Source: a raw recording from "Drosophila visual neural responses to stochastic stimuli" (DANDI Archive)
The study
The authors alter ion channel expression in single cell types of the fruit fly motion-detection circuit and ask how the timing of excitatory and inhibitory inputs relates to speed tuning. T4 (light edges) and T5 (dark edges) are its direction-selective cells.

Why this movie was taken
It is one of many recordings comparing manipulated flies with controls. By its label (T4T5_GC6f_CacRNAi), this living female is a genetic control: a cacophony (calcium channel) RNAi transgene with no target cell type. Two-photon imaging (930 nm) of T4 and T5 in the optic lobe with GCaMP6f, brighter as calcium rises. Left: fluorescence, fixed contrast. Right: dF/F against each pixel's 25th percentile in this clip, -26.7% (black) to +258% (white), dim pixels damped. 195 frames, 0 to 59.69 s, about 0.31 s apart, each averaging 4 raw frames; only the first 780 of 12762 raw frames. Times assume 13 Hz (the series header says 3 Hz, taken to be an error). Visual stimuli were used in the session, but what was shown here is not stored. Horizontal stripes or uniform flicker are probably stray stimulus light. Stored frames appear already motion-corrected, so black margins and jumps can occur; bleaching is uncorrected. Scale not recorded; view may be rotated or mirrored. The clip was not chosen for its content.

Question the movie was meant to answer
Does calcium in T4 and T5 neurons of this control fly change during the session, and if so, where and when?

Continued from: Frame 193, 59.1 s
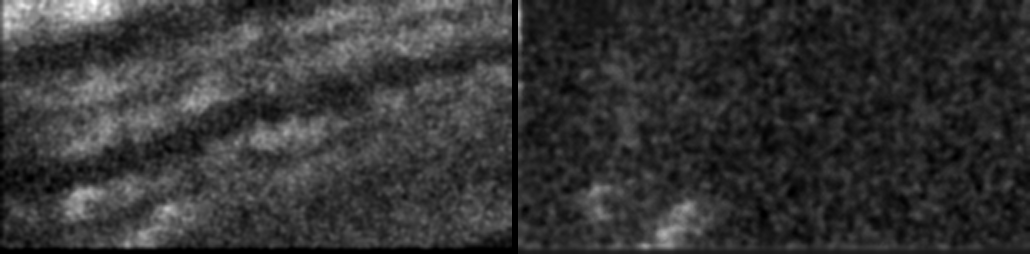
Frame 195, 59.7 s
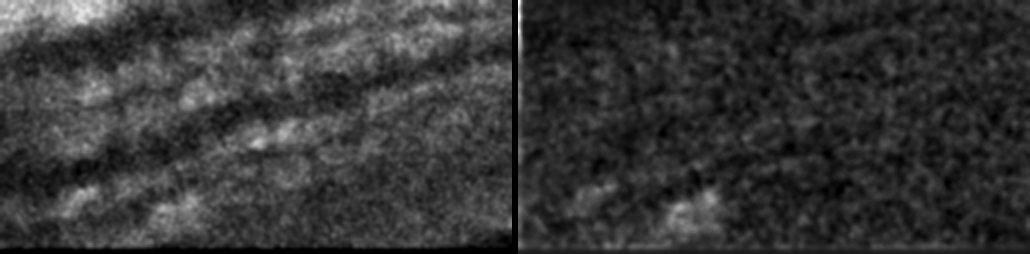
The response to the third brightening is still running as the clip ends, with its leading activity passing inward along the lowest process. The part at the tissue margin keeps fading, while the inner part extends and resolves by 59.7 s into two hotspots, probably separate terminals or small clusters. Neighbouring landmarks do not shift the same way, so successive recruitment of cells is likelier than displacement. It repeats the passage along the lowest band at 10.2-11.4 s, and would fit an edge crossing adjacent receptive fields.

The group below the dark gap falls to about 20% above rest, so its drive may be ending. The faint signal above the gap is nearly lost in noise. The resting clump looks crisper without a clear dF/F rise, so focus is likelier there than activity.

Across this minute, after a brief decay at the opening, these control neurons gave five local calcium episodes: three as stray light rose and two as it fell. None came while light was steady. Visual drive is therefore very probable, although which pattern or direction was shown is not recorded.

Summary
From other work, T4 and T5 respond to light and dark edges, respectively (PMC5582866). Preferred-direction motion depolarizes the cells, calcium enters through voltage-gated channels, and GCaMP6f brightens. The processes seen here are probably lobula plate terminals, arranged in layers by direction and retinotopically within each layer.

After a weak rise that decayed within about 1.5 s, the neurons rested until about 8 s, then gave five local calcium episodes. Three began at the same end of the bands as stray light rose: 8.3-14 s, the largest, spreading to several bands by 12.0 s; 33.2-36.9 s, led by one group below the dark gap and then passing through the resting clump to cells beyond it; and 57.2 s to the end. Two came as stray light fell, 24.9-27.1 s and 46.8-51.7 s: weak and diffuse near that same end, then stronger at the opposite end. The cells were quiet while light was steady, high or low.

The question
Answered for this first minute. Calcium in T4/T5 processes changes in local groups at the times above. The rest at 7.7 s, broad activity at 12.0 s and near-complete return at 13.8 s show it best; 34.5-35.1 s, 26.5 s, 49.8-51.1 s and 59.1-59.7 s show later responses.

The additive light offset cycles about every 25 s and rises and falls at nearly the same times in three other controls. Visual drive is therefore very probable, but the pattern and direction shown are not recorded. The movie cannot separate T4 from T5 or assign layers, and covers only about the first minute of a roughly 16-minute session. Responses in this control suggest working transmission, but say nothing about cacophony without a knockdown comparison.

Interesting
1. Brightening and darkening mostly engage different cells: rising light drives one end and the middle, falling light mainly the opposite end. These could be T4 and T5, respectively, or cells with different preferred directions. Sure of the difference, unsure of the cause; present single light and dark edges in each direction.

2. Activity passes between neighbouring groups, especially at 10.5-12.6, 34.8-36.0 and 58.8-59.7 s. This could be an edge crossing the retinotopic map, or cells with different delays. Sure of the succession, unsure of the cause; reverse the edge and vary its speed, which should reverse and rescale an edge-driven sequence.

3. The group that leads the first response rests by 11.4 s, then fires again, about twice as strongly, at 12.6-13.2 s, but only once at 33-36 s. A second moving feature or cells with different delays could explain it. Sure of the second rise, unsure of the cause; compare the many cycles in the full recording with the stimulus log.

